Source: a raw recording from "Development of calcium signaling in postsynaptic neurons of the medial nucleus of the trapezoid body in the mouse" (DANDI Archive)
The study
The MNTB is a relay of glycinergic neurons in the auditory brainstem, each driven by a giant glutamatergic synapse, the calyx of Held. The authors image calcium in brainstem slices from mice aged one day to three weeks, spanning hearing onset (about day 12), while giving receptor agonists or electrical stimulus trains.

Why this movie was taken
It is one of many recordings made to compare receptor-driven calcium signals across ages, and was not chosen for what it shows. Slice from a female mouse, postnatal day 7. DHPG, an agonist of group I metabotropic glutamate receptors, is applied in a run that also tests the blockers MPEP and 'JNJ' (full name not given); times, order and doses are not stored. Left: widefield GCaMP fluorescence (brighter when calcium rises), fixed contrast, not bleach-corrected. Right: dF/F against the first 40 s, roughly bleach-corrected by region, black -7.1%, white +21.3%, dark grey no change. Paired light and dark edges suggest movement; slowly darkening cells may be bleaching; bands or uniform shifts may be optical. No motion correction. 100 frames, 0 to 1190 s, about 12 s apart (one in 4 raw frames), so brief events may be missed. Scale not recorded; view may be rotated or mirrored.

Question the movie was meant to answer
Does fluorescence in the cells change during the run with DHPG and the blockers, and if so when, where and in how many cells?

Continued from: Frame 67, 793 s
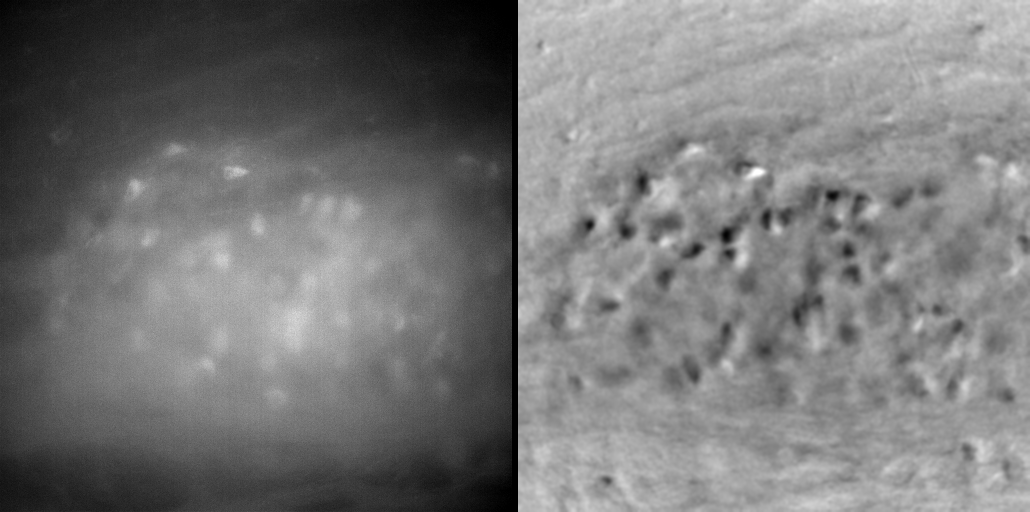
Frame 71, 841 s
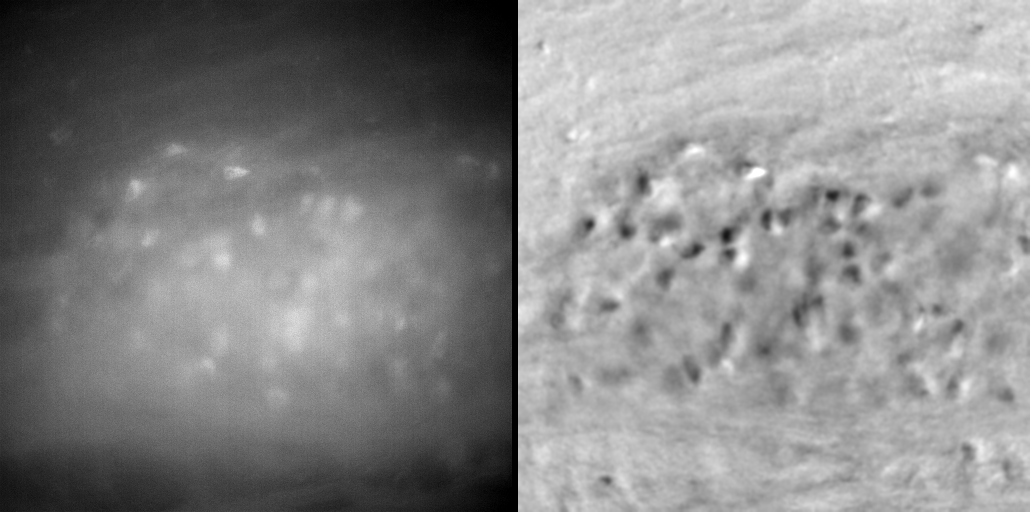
The MNTB neurons show no shared calcium response of their own through 841 s, although light over the nucleus continues to rise, from about 7% to 10% dF/F, with no reversal. The cell-poor tissue is brightest at 841 s but falls at 805 and 829 s and recovers between. Those falls are the banded flicker, which the nucleus does not share, so the slow climb seen at 793 s is still under way beneath it. The somata are carried up with the tissue between them, which points to added light rather than release from neuronal stores.

One dim, soma-sized profile near the middle of the nucleus behaves differently. It sits inside a darker ring, and by 841 s its core has gone from darker than its surroundings to about as bright. Its outline shifts within the ring as this happens, so a cell moving, swelling or coming into focus is more likely than a calcium rise, though one is not excluded.

If DHPG is present, any mGluR1 or mGluR5 response is too weak, brief or diffuse to separate from the added light.

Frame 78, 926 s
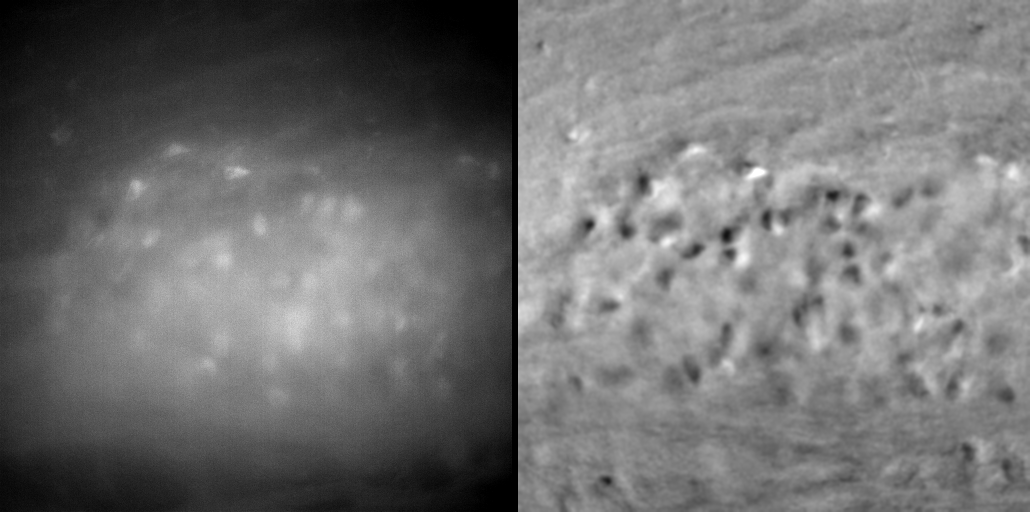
The MNTB neurons still show no shared calcium response of their own through 926 s. The raised-light period reaches its plateau, with dF/F over the nucleus near 11 to 12% from about 853 to 902 s, and then starts to end, falling to 11% by 914 s and 10% by 926 s. The tissue beyond the nucleus drops much more steeply at 926 s because a banded flicker dip coincides with the shared fall. The somata keep their dark and light edges and sink with the tissue between them.

A decaying DHPG response, or a blocker cutting one off, should show as a fall in receptor-bearing somata. Nothing here singles them out, so withdrawal of light added across the field is the better explanation. Light over the nucleus has been raised since 745 s, about three minutes, which would suit a solution passing through the bath, but that is a guess.

The dim profile inside a dark ring brightens further until about 889 s and keeps that level while the shared light begins to fall. Because it does not fall with the rest, a lasting change of position, shape or focus fits it better than a drug-evoked calcium rise.

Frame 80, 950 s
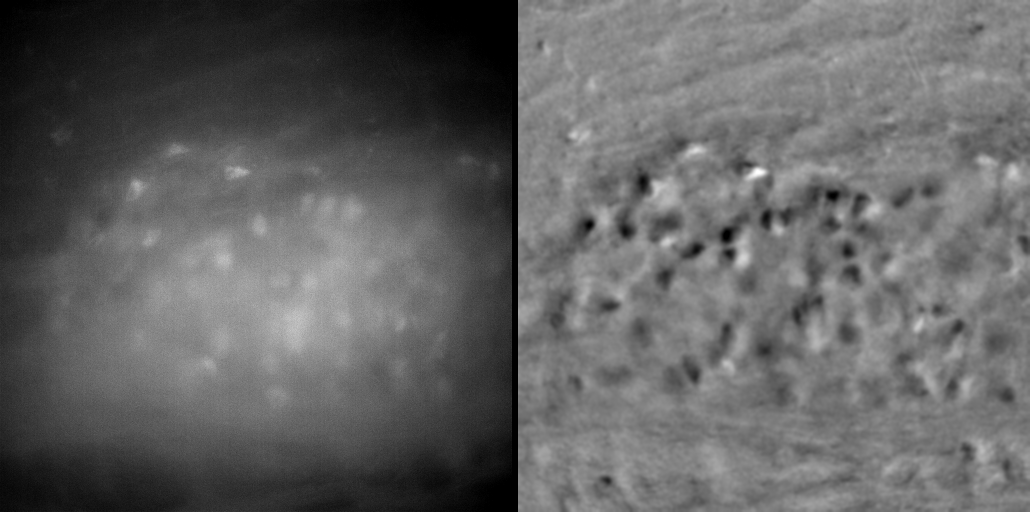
The MNTB neurons still show no calcium response of their own through 950 s, as the raised-light period goes on ending. The nucleus dims in both steps, from about 10% dF/F at 926 s to 8.5% at 938 s and 6% at 950 s. The tissue beyond it seems to pause or lighten at 938 s because the banded flicker returns to its higher level just as the shared light falls. By 950 s both regions drop together. The 926 s fall was therefore the beginning of a sustained decline, not a one-frame dip.

The nuclear decline has run smoothly since 902 s, so the same loss of added light explains it without a separate change in excitation. A blocker lowering resting calcium could dim the nucleus, but it should darken receptor-bearing somata against their surroundings. Instead the somata sink with the tissue between them and keep the same paired edges. A diffuse fall in neuronal calcium could still be hidden.

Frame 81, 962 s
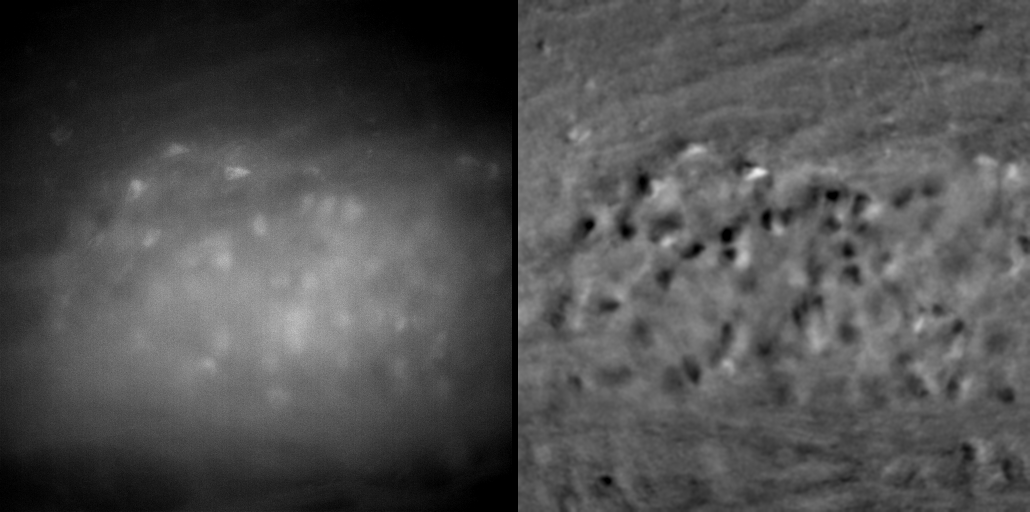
The MNTB neurons still show no calcium response of their own between 950 and 962 s. The shared light keeps falling: the nucleus loses about 2% of its fluorescence in this step, nearly as much as in the previous one. The cell-poor tissue on both sides loses about twice as much light, because the banded flicker drops to its lower level at the same moment. The nucleus therefore stands out as lighter because its surroundings fell, not because its neurons gained calcium. GCaMP fluorescence shows no brightening soma, and the same cells keep their paired edges, so the slice has hardly moved.

Together with the decline since 902 s, this returns the nucleus most of the way toward its level before the rise. Removal of light added across the field explains the shared part best, and flicker the excess beyond the nucleus. A small calcium change in the nucleus could be hidden, but it should favour receptor-bearing somata over the tissue between them, and none stands out. Whether DHPG or a blocker is present remains unresolved.

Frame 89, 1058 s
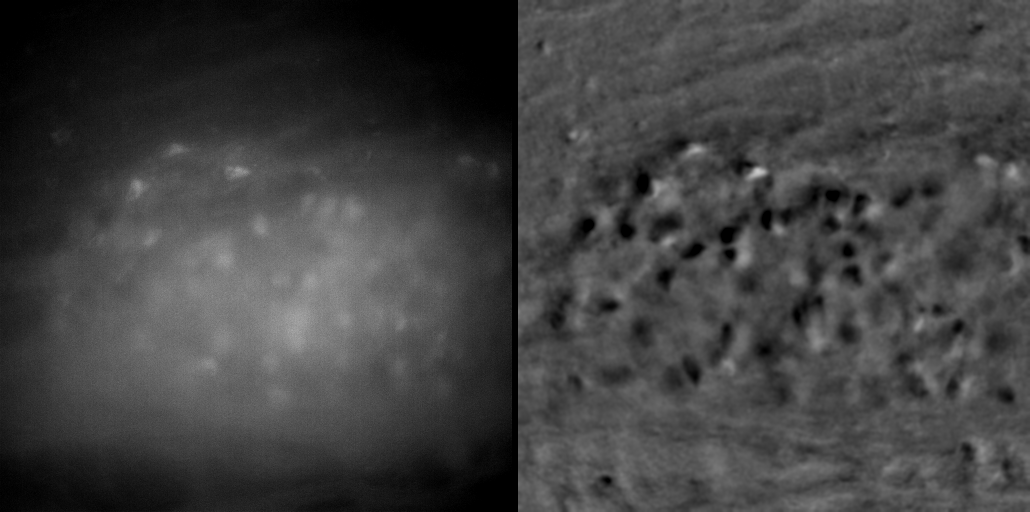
The MNTB neurons still show no calcium rise through 1058 s. The last of the added light fades by about 974 s, and the nucleus then dims steadily, losing about 5% of its fluorescence between 962 and 1058 s. The tissue beyond it rises back from a flicker dip by 986 s and ends with less net change, so the nucleus no longer looks lighter than its surroundings.

Across the nucleus and its edge, the loss over the later part scales with how bright the tissue is. That is what bleaching predicts, and it differs from the earlier falls, when bright and dim tissue lost similar amounts of light. Slightly weaker excitation would look alike.

Dark patches over many somata look deeper in dF/F, but the tissue between them sinks as well. Contrast between most somata and their immediate surroundings falls only a little in this interval. A slow fall in resting calcium, perhaps from blocking tonic mGluR1 or mGluR5 activity, is not excluded, but no group of somata clearly drops away from its neighbours. DHPG's arrival remains unresolved.

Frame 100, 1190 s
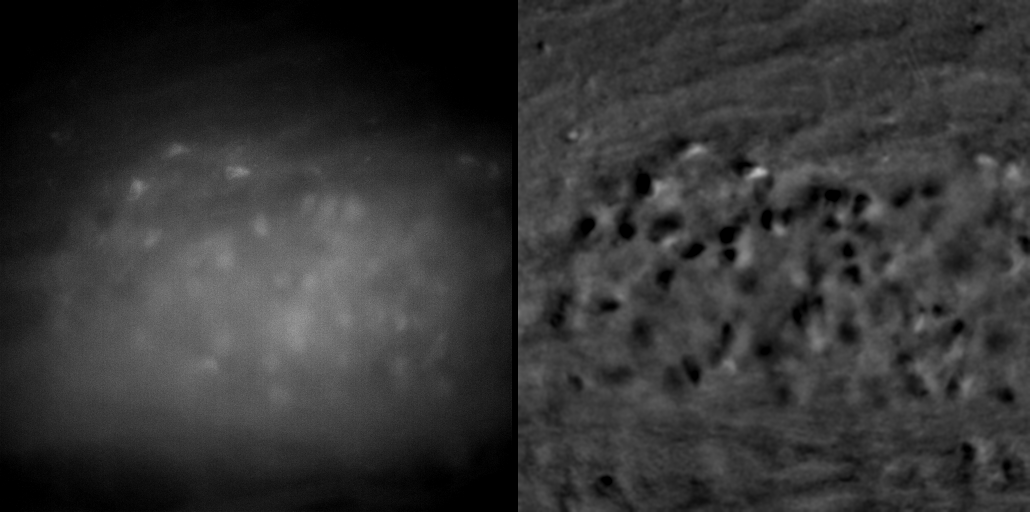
The MNTB neurons end the run without a visible calcium response: between 1058 and 1190 s no soma brightens against its neighbours, and only a few lose slight further contrast. Nuclear fluorescence keeps fading, by about 3 to 4%, at a rate that suits bleaching. The cell-poor tissue wavers with the banded flicker and is at its lowest at 1190 s. dF/F near zero at the end is not evidence of recovery, because the bleaching correction sets the last 40 s close to baseline.

Across the sampled run, the light over the whole field rose twice, from about 132 to 361 s and from about 745 to 974 s, without lifting somata above the tissue between them. Slice movement and bleaching continued throughout. The two rises may mark solution changes, perhaps including DHPG, but the file does not say so.

DHPG may have been blocked by MPEP and JNJ, coupled weakly to calcium in these postnatal day 7 neurons, or evoked only brief, weak or diffuse signals. Without drug times, the movie cannot separate these.

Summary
MNTB principal neurons are glycinergic relay cells, each normally driven by one calyx of Held. DHPG bypasses the calyx: mGluR1 or mGluR5 typically acts through Gq and IP3 to release stored calcium, which should brighten whole somata. No such cell-specific rise was visible. Instead, light over the whole field rose twice. The first rise began by 132 s, peaked near 264 s (about 8% dF/F over the nucleus) and was mostly gone by 361 s. The second began by 745 s, peaked near 902 s (about 12%) and was mostly gone by 974 s. Bright nucleus and dim surroundings gained and lost similar absolute light, so dF/F looked largest in cell-poor tissue. A separate two-level flicker, in bands that spared the nucleus, caused the abrupt jumps there. The slice slid throughout, by about 0.8 of a soma width, fastest before about 350 s. Overall nuclear fluorescence fell about 17%, in keeping with bleaching.

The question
Fluorescence changes clearly, in two periods of about three to four minutes each, but as a field-wide lift rather than in identifiable cells. Of 54 tracked somata, none gained more than 0.5% local contrast at either onset, whereas an added 2% soma rise would have been detected in many. No convincing brief transient appeared at sampled times; events between frames could be missed. By the end 40 somata had lost local contrast and 13 had gained it, gradually, so movement, focus and bleaching prevent a count of true calcium changes. The movie argues against a strong, lasting response confined to many neurons. It cannot exclude a weak or diffuse one, or separate blockade by MPEP and JNJ from weak coupling or failed delivery.

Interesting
1. The two lifts resemble solution periods. A DHPG-only recording from the same animal shows one similarly uniform lift, from about 130 to 330 s, and two other blocker runs show two lifts in their dim tissue. The drug solution may fluoresce or alter the bath optics, or diffuse neuropil and glial calcium may contribute. Confidence in the lifts is high, in their link to a solution moderate, in a calcium cause low. DHPG over a slice without GCaMP would test this.

2. Initially bright somata lose about 80% of their local contrast, far more than the loss of total light, while a few angular cells at the nucleus's edge become more distinct. They may be leaving and entering focus, or somata may bleach faster or begin with high resting calcium after slicing. Confidence in a calcium cause is low. A calcium-insensitive red marker with repeated z-stacks would test this.

3. One dim profile inside a dark ring brightens against its surroundings from about 793 to 889 s and stays so. Its shifting outline suggests a cell moving, swelling or refocusing. It overlaps the second lift but does not reverse with it, so confidence in a drug response is low. Repeating the solution change at full rate would show whether it recurs.

